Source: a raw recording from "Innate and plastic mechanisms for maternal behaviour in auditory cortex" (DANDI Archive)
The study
The authors image calcium in excitatory or inhibitory neurons of the auditory cortex of female mice while playing tones, recorded pup distress calls, or calls made faster or slower. They ask how much cortical sensitivity to pup calls is innate, and how experience and oxytocin shape it.

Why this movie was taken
It is one of many raw recordings, not chosen for what it shows, from animals given different sounds. This virgin female (C57BL/6) was co-housed with a mother and litter; slowed calls were played then while her oxytocin neurons were inhibited with halorhodopsin. Imaging was 24 h after her first pup retrieval. Prototypical calls (those with the most common interval between syllables) were played during the recording; the session name appears to list calls 71b, j6a and 61f. Sound times are not stored. One grey panel: in vivo two-photon imaging of synapsin-driven GCaMP6f in neurons, brighter as calcium rises with firing. About 3.9 frames/s; the clip runs 0 to 59.14 s, from raw frames 199-432 of 1220. Running mean of 3 frames (0.8 s), slight smoothing, fixed contrast, gamma 0.7, enlarged 1.5-fold; motion and bleaching not corrected. Scale unknown; the picture may be rotated or mirrored.

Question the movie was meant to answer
Do neurons in this field change brightness while prototypical pup calls are played and, if so, which ones, when and for how long?

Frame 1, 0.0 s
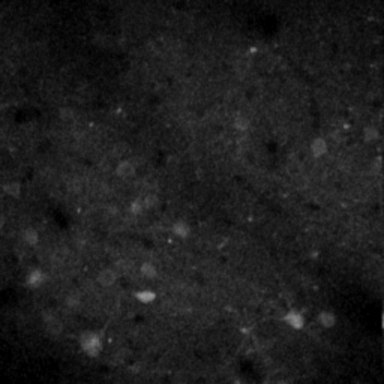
This is a patch of auditory cortex in a living mouse, where excitatory pyramidal cells and local inhibitory neurons share a dense mesh of axons and dendrites. Sound reaches them through the thalamus. When synaptic input makes a neuron fire, calcium enters through voltage-gated channels and GCaMP6f brightens, then fades over roughly a second as calcium is cleared. Synapsin drives the sensor in both neuron classes, so brightness alone cannot identify cell type. The test is whether prototypical pup calls recruit particular neurons in this female, whose oxytocin neurons were silenced while she heard slowed calls during co-housing.

At this moment the population looks mostly quiet: many cell bodies barely stand out from the neuropil, and some are faint rings, as expected when the sensor stays out of the nucleus. A few neurons are much brighter, including a compact spindle-shaped cell and an angular one with fine processes beside a dimmer round neighbour. They may be firing, or may simply hold more sensor or resting calcium; one frame cannot separate these. Small bright points are probably dendrites or axonal swellings, and the dark gaps probably blood vessels. This frame is the reference for later rises, which cannot be tied to individual calls without sound times.

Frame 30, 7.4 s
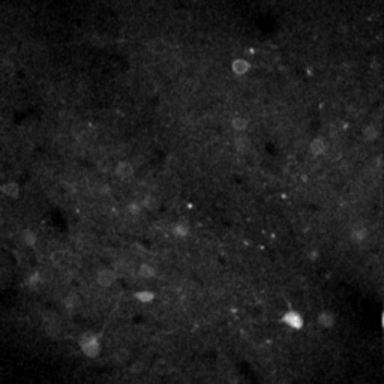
The angular neuron fires a strong burst early in this interval: its soma is already climbing within the first half second, and by 1.3 s the soma and several dendrites are bright together, staying so at 2.6 s. Spikes spreading back into the dendrites probably open calcium channels there. The dendrites fade substantially by 4.9 s while the soma stays more than twice its starting level through 7.4 s. Thin processes clear calcium faster, though the lingering somatic signal may also mean continued firing.

Two other neurons join about a second later. A ring-shaped cell in the far part of the field, barely visible at first, and a wedge-shaped cell at the left edge both light up around a dark nucleus from about 1.0–1.3 s, peak together near 1.8 s and fade over the next two seconds. The ring-shaped neuron rises again to a second peak near 7 s; the wedge-shaped cell does not. The nearly simultaneous rise of separated cells fits common input, such as a call, but spontaneous activity could do the same. A scatter of points comes on by 6.1 s, probably co-active axonal swellings or dendrites of an out-of-plane cell. The spindle-shaped cell and the angular neuron's round neighbour show no comparable rise, so recruitment is sparse.

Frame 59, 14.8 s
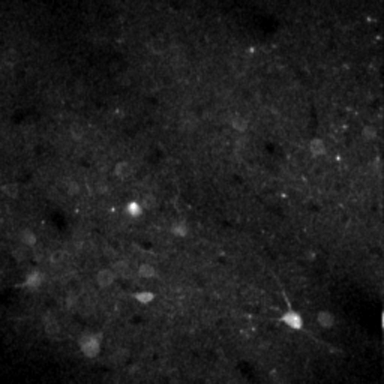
Activity passes to a different neuron. A compact cell that was only a faint blur at 7.4 s is among the brightest by 8.7 s. It dims partly by 13.6 s, then rises again at 14.8 s. GCaMP6f should largely decay within a second or two of a brief burst, so over six seconds of signal probably means repeated firing, though slow calcium clearance could contribute. Its onset coincides with a brief flash of branching processes elsewhere in the field, mostly gone by 10.0 s, which hints at a shared volley of input.

The ring-shaped neuron fades by 8.7 s and is lost in the neuropil by 10.0 s, so its second response was brief. The angular neuron's soma declines until 13.6 s, then its dendrites light up again at 14.8 s, marking a second burst. A cell near the left edge brightens with its processes around 12.3–13.6 s. These staggered onsets argue against one common drive, but without sound times, call-evoked and spontaneous firing remain inseparable.

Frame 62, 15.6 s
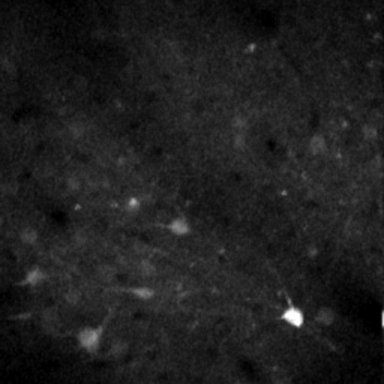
The brain itself probably moves here, perhaps because the animal shifted or braced, so most of these changes say little about firing. Cells across the field slide the same way together, and within 0.8 s the round somata and many small points fade. Meanwhile the spindle-shaped cell and two other somata gain processes that were faint or hidden before. A new depth coming into focus explains this simultaneous swap better than many neurons starting and stopping together. The compact cell's quick dimming is therefore not good evidence that it stopped firing.

The angular neuron is the best candidate for real activity: its soma and dendrites were already rising by 14.8 s, before the tissue moved, and its soma keeps brightening afterwards, as expected if calcium is still building during a burst. Even so, the new plane may simply cut through a brighter part of its soma, so the height of this peak is uncertain.

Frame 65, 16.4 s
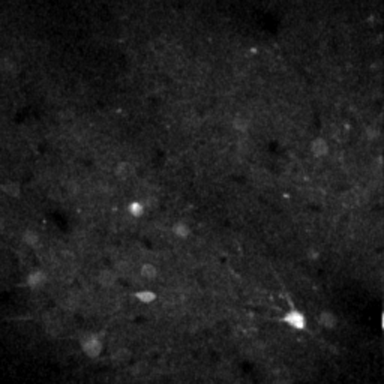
The brain settles back toward its earlier position, and the focal plane returns with it. All the cells drift together in one direction by 16.4 s. The spindle-shaped cell loses its long process and becomes compact again, two other somata dim and lose their processes, and a faint ring-shaped soma beside the spindle-shaped cell comes back into view. This gradual reversal, shared by unrelated cells, supports the movement reading: those swaps were changes of depth, not bursts of firing.

The return also helps test the two active neurons. The compact cell is bright again by 16.4 s, so its calcium probably stayed high while it was partly out of focus, though new spikes could add to it. The angular neuron's soma remains very bright, and several dendrites and nearby points reappear around it. In this plane its dendrites had faded between bursts, so seeing them now suggests that the burst starting near 14.8 s was real and its calcium has not yet cleared.

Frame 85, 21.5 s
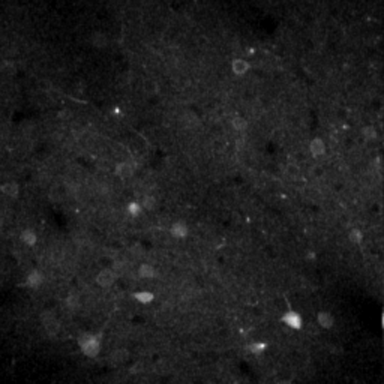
Activity now passes through several neurons in turn while the angular neuron's burst winds down. Its dendrites and the nearby points stay lit through 17.2 s, then largely fade by 18.9 s, while its soma dims more slowly. This matches the first burst and supports faster calcium clearance in thin processes. The compact cell also declines, most clearly after 18.9 s, so its firing has probably slowed.

A round neuron near the left edge brightens about fourfold with a process at 18.2 s and fades over the next second or so. By 19.7 s a small soma below the angular neuron switches on and stays bright. Long branching processes also light up elsewhere, strongest near 20.3 s, probably dendrites of a neuron outside the plane. By 21.5 s the far ring-shaped neuron that fired near 1.8 and 7 s begins a third response, and another cell with a thin process joins in.

The spindle-shaped cell drifts down only modestly and the tissue has settled, so a depth change explains these several-fold rises poorly. Successive pup-call syllables could recruit such a sequence, but so could spontaneous firing.

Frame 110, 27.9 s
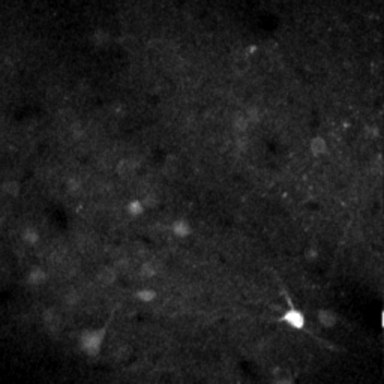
The angular neuron fires again. From about 26.4 s its soma and a long dendrite brighten together, and the soma roughly doubles by 27.4 s while the tissue is still. By 27.9 s the soma is brighter still, with a second process visible on the opposite side, but the tissue has by then shifted and the spindle-shaped cell dims, so a changed plane may contribute to this last gain. Bursts now begin near 1, 15 and 27 s, a spacing that could follow repeated calls, but three events cannot establish a rhythm.

Before this, the far ring-shaped neuron reaches its strongest response so far, near 22.8 s, then fades through 24.6 s. The gradual climb over more than a second suggests several spikes. A spray of dendrites flashes nearby from 23.0 s and largely fades by 25.9 s, probably from a neuron whose soma lies just outside the plane. The compact cell rises again from 23.6 s and holds through 25.9 s, while the small soma below the angular neuron fades. Firing therefore stays sparse and staggered, and its link to the calls remains untested.

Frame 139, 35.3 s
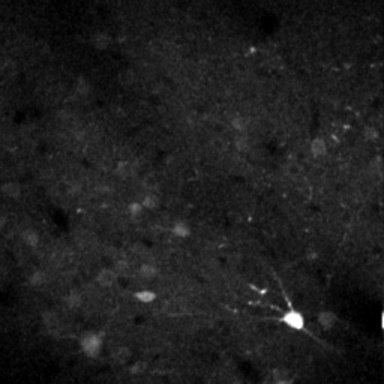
The angular neuron fires again near the end of this interval, just as the brain makes a second large movement. The tissue slides sideways from about 31.7 s and stays displaced, then jolts at 34.3–34.8 s and returns by 35.3 s. The spindle-shaped cell and compact cell both change brightness with it, so the sudden gain in the angular soma at 34.3 s could come partly from a new plane. Its dendrites are better evidence: they were dark at 33.8 s, climb from 34.6 s and are still climbing, with the soma bright, once the tissue is back in place at 35.3 s. Burst onsets near 1, 15, 27 and now about 35 s are uneven, which weakens the regular spacing I suggested earlier.

A short forked process beside this neuron leads the main dendrites, brightening from about 33 s to a peak near 35.3 s. It may be one of its branches receiving strong local input, or a neighbour's axon or dendrite; its connection to the soma is not visible. It remains bright after the tissue returns, so movement alone does not create it.

The compact cell rises once more to a peak near 29.7 s as the earlier shift resolves, then fades to near its resting level by 32.5 s, probably as its firing stops. Points and thin processes flash near 30–31 s while the tissue is still, and mostly fade by 32.8 s, probably brief axonal or dendritic activity.

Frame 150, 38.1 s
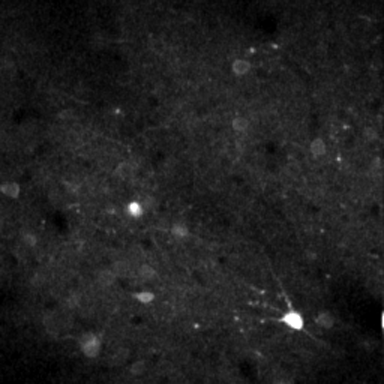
Activity spreads to three other neurons in quick succession while the angular neuron's burst winds down. The wedge-shaped cell at the left edge leads: its cytoplasm and a thin process light up from 36.4 s around a dark nucleus, peak near 37.1 s and are fading by 38.1 s, consistent with a brief burst. The compact cell begins rising near 37.1 s, is bright by 37.6 s and stays so, probably renewed firing after its earlier fade. The far ring-shaped neuron, active several times before, also rises from 37.1 s and peaks near 37.9 s, a much smaller response than at 22.8 s. Slight tissue movement may contribute to that ring, but hardly explains the compact cell's large rise beside stable neighbours.

The forked process fades from about 35.5 s, while the angular neuron's main dendrite holds until 37.1 s and then drops within half a second, so the two do not share one time course. Its soma remains too bright to show whether calcium is falling. Scattered points appear around it at 38.1 s, probably active axonal swellings or dendrites.

Onsets within about a second could reflect shared drive from a call or a spontaneous network event.

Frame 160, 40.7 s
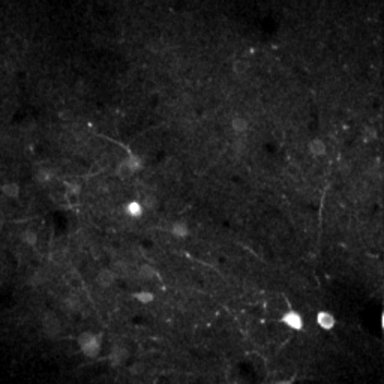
The round neighbour of the angular neuron, quiet until now, fires its first clear burst. Its soma begins to rise around 39.4 s, is distinct by 39.9 s and is very bright by 40.7 s, about seven times its resting level, with a dimmer nucleus inside lit cytoplasm. The continuing climb suggests several spikes rather than one. A long thin process leading toward this cell brightens alongside it, probably its dendrite, though the join is not visible. The tissue is nearly still and the spindle-shaped cell only drifts down, so a depth change hardly explains this rise. The compact cell climbs again over the same second, by about half, after dimming until 39.4 s, so the two cells may share a drive.

Before that, a forked dendritic tree next to the compact cell lights up by 38.7 s, peaking near 39.3 s; one branch fades by 40.7 s while the blurred soma at its base stays visible, probably a cell partly out of plane. Part of the tree lies where branches flashed near 20.3 s, so it may be the same neuron. Other fine processes come on from 39.9 s, so activity is spreading more widely than before.

The far ring-shaped neuron fades smoothly from 37.9 to 39.7 s, as calcium clearance would produce.

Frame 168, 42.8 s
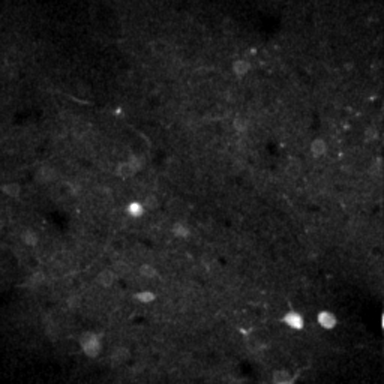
The wider burst of activity dies down and the far ring-shaped neuron fires briefly once more. Barely visible at 40.7 s, it has bright cytoplasm around a dark nucleus by 41.5–41.7 s, peaks near 42.0 s and is fading by 42.5 s. The fast rise and slower fall fit a short burst, and neighbouring somata do not brighten with it. It last responded near 37.9 s, so this cell tends to give repeated brief responses rather than long elevations.

The forked tree beside the compact cell, the fine processes across the field and the long process leading to the round neighbour fade between 41.0 and 42.0 s. The round neighbour's soma dims only modestly, so that process could be its dendrite clearing calcium faster, though it may belong to another cell. The compact and angular cells remain bright, from lingering calcium or continued firing.

A short forked process near the angular neuron builds from 42.0 s, probably local dendritic or axonal activity. Other processes and a soma at the near edge emerge around 42.5 s as the tissue shifts slightly, so some of these may reflect a depth change.

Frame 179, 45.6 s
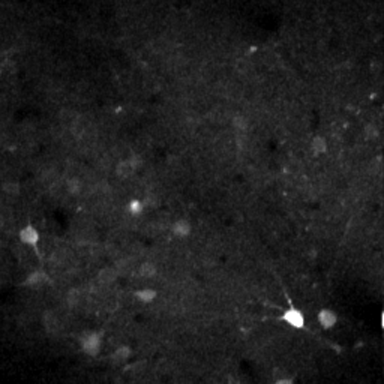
The angular neuron starts a new burst while several other cells fire one after another. Its dendrites emerge around 44.5 s and light up on several sides by 45.6 s, as calcium probably rises with spikes spreading into them. Its round neighbour dims over the same seconds, so the two adjacent cells are not locked together. Burst onsets near 1, 15, 27, 35 and now 44.5 s remain irregular.

Before this, a long dendrite-like process brightens from 43.3 s, peaks near 43.8–44.0 s and fades by 45.1 s. It appears continuous with a soma near the left edge that brightens about threefold with it, in the same place as the cell and process that lit at 12.3–13.6 s, so this neuron has probably fired again. The far end of the process approaches the dimming compact cell. Slight tissue movement at 43.8 s may contribute. A ring-shaped soma at the near edge peaks around 44.5 s, then fades.

Between 45.1 and 45.6 s, the round left-edge neuron brightens sharply with its process, probably firing again as at 18.2 s. The spindle-shaped cell stays similar, arguing against depth change alone.

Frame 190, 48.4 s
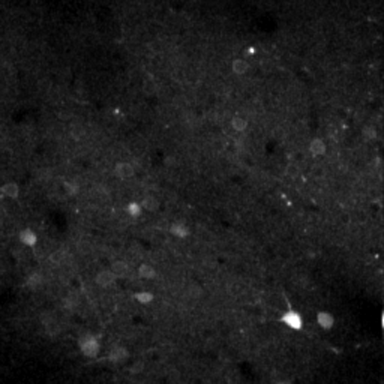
The angular neuron's burst winds down unevenly across its dendrites. Its branches are still lit at 46.1–46.6 s, but the finer ones fade by 47.1–47.4 s, while the stem of one dendrite remains visible through 48.4 s. A thicker stem has less membrane per volume and probably clears calcium more slowly. The soma starts to dim as well, but only modestly, and it is partly too bright to measure.

The round left-edge neuron also relaxes: its process weakens and its soma dims by 48.4 s, consistent with a brief burst. The compact cell falls gradually, so its firing has probably slowed.

The far ring-shaped neuron gives another short response, its weakest so far: it emerges by 47.4 s, peaks near 47.9 s and dims by 48.4 s. A point beside it and a separate pair of points brighten around 47.9 s, possibly active axonal swellings. The tissue returns to its usual plane by about 47 s and then stays still, which sharpens several quiet ring-shaped somata but does not explain these brief rises. At the left edge the wedge-shaped cell begins to brighten at 48.4 s, probably the start of firing.

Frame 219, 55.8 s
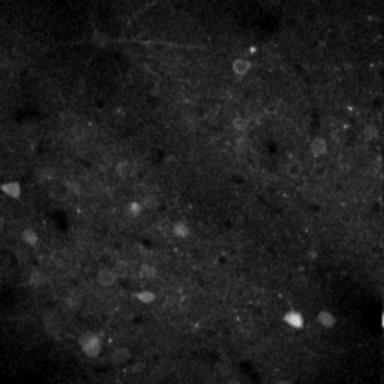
The wedge-shaped neuron at the left edge becomes the most active cell, firing at least two bursts. Its cytoplasm and a thin process brighten from 48.6 s to a peak near 49.2 s, dim by 51.5 s, then rise again from 52.0 s to a peak near 53.0 s, about 1.7 times the first. The process fades by 54.5 s, while the soma declines more slowly through 55.8 s. The tissue is steady through both rises and the spindle-shaped cell changes little, which argues against a depth change.

The angular neuron shows no new burst: its dendritic stem weakens and its soma falls clearly from about 50 to 55.8 s, as calcium clears. The round left-edge neuron and the compact cell also decline, the compact cell to near its resting level by 55.6 s.

A branching process near the angular neuron flashes at 50.9 s. By 55.8 s the far ring-shaped soma brightens again as long branches radiate elsewhere, probably another neuron's dendrites. Shared input is possible, though a brief tissue movement near 55 s may contribute.

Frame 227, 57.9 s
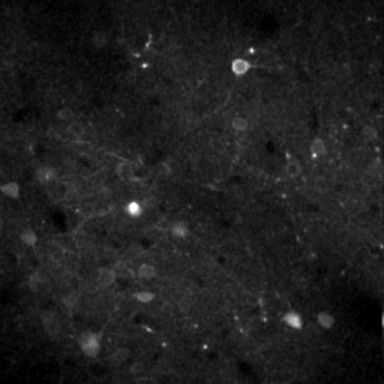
The compact cell fires its clearest new burst since it last faded, while the far ring-shaped neuron, already rising, strengthens about a second later. The compact soma starts rising by 55.8–56.1 s, is very bright by 56.6 s and stays so through 57.9 s, so spikes probably continue or calcium has not yet cleared. The ring-shaped neuron climbs in two steps: a modest rise from 55.3 s that levels off near 56.6 s, then a sharp one to 57.6–57.9 s, its nucleus still darker. The second step probably marks a further group of spikes. It now matches this cell's strong response at 22.8 s. Fine processes emerge beside it, probably its dendrites filling with calcium.

The radiating branches fade by 56.8 s, a brief event. Other processes light up near the compact cell from 56.6 s, and bead-like strings appear near the angular neuron and, by 57.6 s, in the far part of the field, probably active axons. The angular and wedge-shaped somata end the interval dimmer. Several faint rings sharpen, so a small depth shift may contribute, but it hardly explains the two large rises. This clustering fits shared input, though it cannot be assigned to a call.

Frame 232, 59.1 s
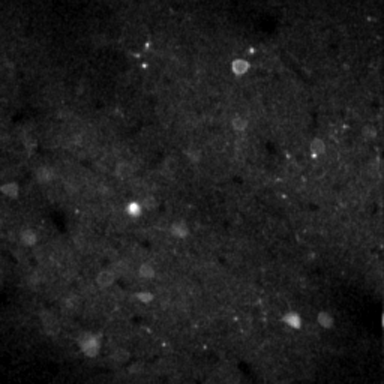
The burst of activity subsides, with many fine processes fading before cell bodies. The far ring-shaped neuron's processes weaken from 58.1 s and are almost gone by 58.9 s, while its soma dims only moderately. The compact cell stays very bright, falling slightly, so its calcium has not cleared or it is still firing. Processes near it also fade, and the beads beside the angular neuron decline after about 58.4 s, as expected if thin branches clear calcium faster. The bead-like points in the far part of the field are the exception: they stay bright to 59.1 s, so the axon they probably belong to may still be firing.

The tissue stays almost still over this last second, so falling calcium explains the fading better than movement, although a small change of depth cannot be excluded.

Over the minute, a sparse set of neurons changed brightness, from brief responses to elevations lasting several seconds, with the angular neuron bursting repeatedly. Without sound times, none can be called a pup-call response, or attributed to experience or oxytocin.

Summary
Auditory cortical neurons receive sound-driven and ongoing input through a dense neuropil. When they fire, calcium enters and GCaMP6f brightens, then fades as calcium is cleared. In this field, activity was sparse and mostly staggered. The angular neuron was the most persistent: its soma and dendrites brightened together near 1, 15, 27, 35 and 44.5 s, and its soma had clearly declined by 59.1 s. The compact cell rose near 8, 14, 24, 37, 40 and 56 s, often staying bright for several seconds. The far ring-shaped neuron gave repeated brief responses, peaking near 1.8, 7, 22.8, 37.9, 42, 47.9 and 57.9 s, strongest and about equal at 22.8 and 57.9 s. The wedge-shaped cell peaked near 1.8, 37, 49 and 53 s, the round left-edge neuron near 18.2 and 46 s, and the angular neuron's round neighbour fired from 39.4 s. Thin processes usually faded before somata, probably because their larger surface relative to volume alters calcium decay; dendrite diameter is known to affect both the size and decay of calcium transients (PMC4107854). Brain movement, largest at 15.6 and 34.6 s, shifted the focal plane and mimicked some activity.

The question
The movie answers this partly. Individual neurons do change brightness during the session in which prototypical calls were played. The angular neuron (16.4, 38.1 and 45.6 s, against 0.0 s), compact cell (16.4, 38.1 and 59.1 s), round left-edge neuron (45.6 s), round neighbour (40.7 and 45.6 s) and far ring-shaped neuron (22.8 and 59.1 s) give the clearest examples. Responses range from one or two seconds to elevations of many seconds, although slow clearance and saturated somata blur when firing ended. Another recording of this same field, with prototypical and altered calls, shows the angular, compact, round left-edge and round neighbour cells active again, while the wedge-shaped cell stayed dark throughout that clip; these cells are therefore repeatedly active, which is not the same as call-driven. Sound times are missing, so no rise can be assigned to a call rather than spontaneous firing. One animal without a silent or untreated comparison cannot reveal effects of experience or oxytocin.

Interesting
1. The angular neuron's soma recovers less between bursts as they come closer together: to about 1.1 times its starting level before the burst near 15 s, 1.5 times before that near 27 s, but roughly 2.7 times before those near 35 and 44.5 s. Calcium may accumulate, or it may fire tonically between bursts. I am confident of the elevation, less of its exact size because the tissue was displaced before 35 s, and unsure of its cause. Cell-attached recording during imaging, plus a cell-type marker, would test this.

2. Adjacent neurons follow different schedules: the round neighbour is dim at 38.1 s, while the angular cell is very bright, then fires at 40.7 s. They may receive different inputs or differ in excitability; in auditory cortex, responses to natural sounds are known to be sparse and to vary widely even between neighbours (PMC5830453). I am fairly sure of the timing difference; its basis is a guess. Repeated time-stamped calls and silent trials, followed by paired recordings, would help.

3. A forked process beside the angular neuron brightens from about 33 s, over a second before its main dendrites, and fades before they do. It could be a local dendritic calcium event preceding somatic firing, or a neighbour's axon. My confidence is low, because no join is visible and the tissue was displaced at its onset, although the process stayed bright once the tissue returned. Fast volumetric imaging with sparse labelling could trace its origin and order.

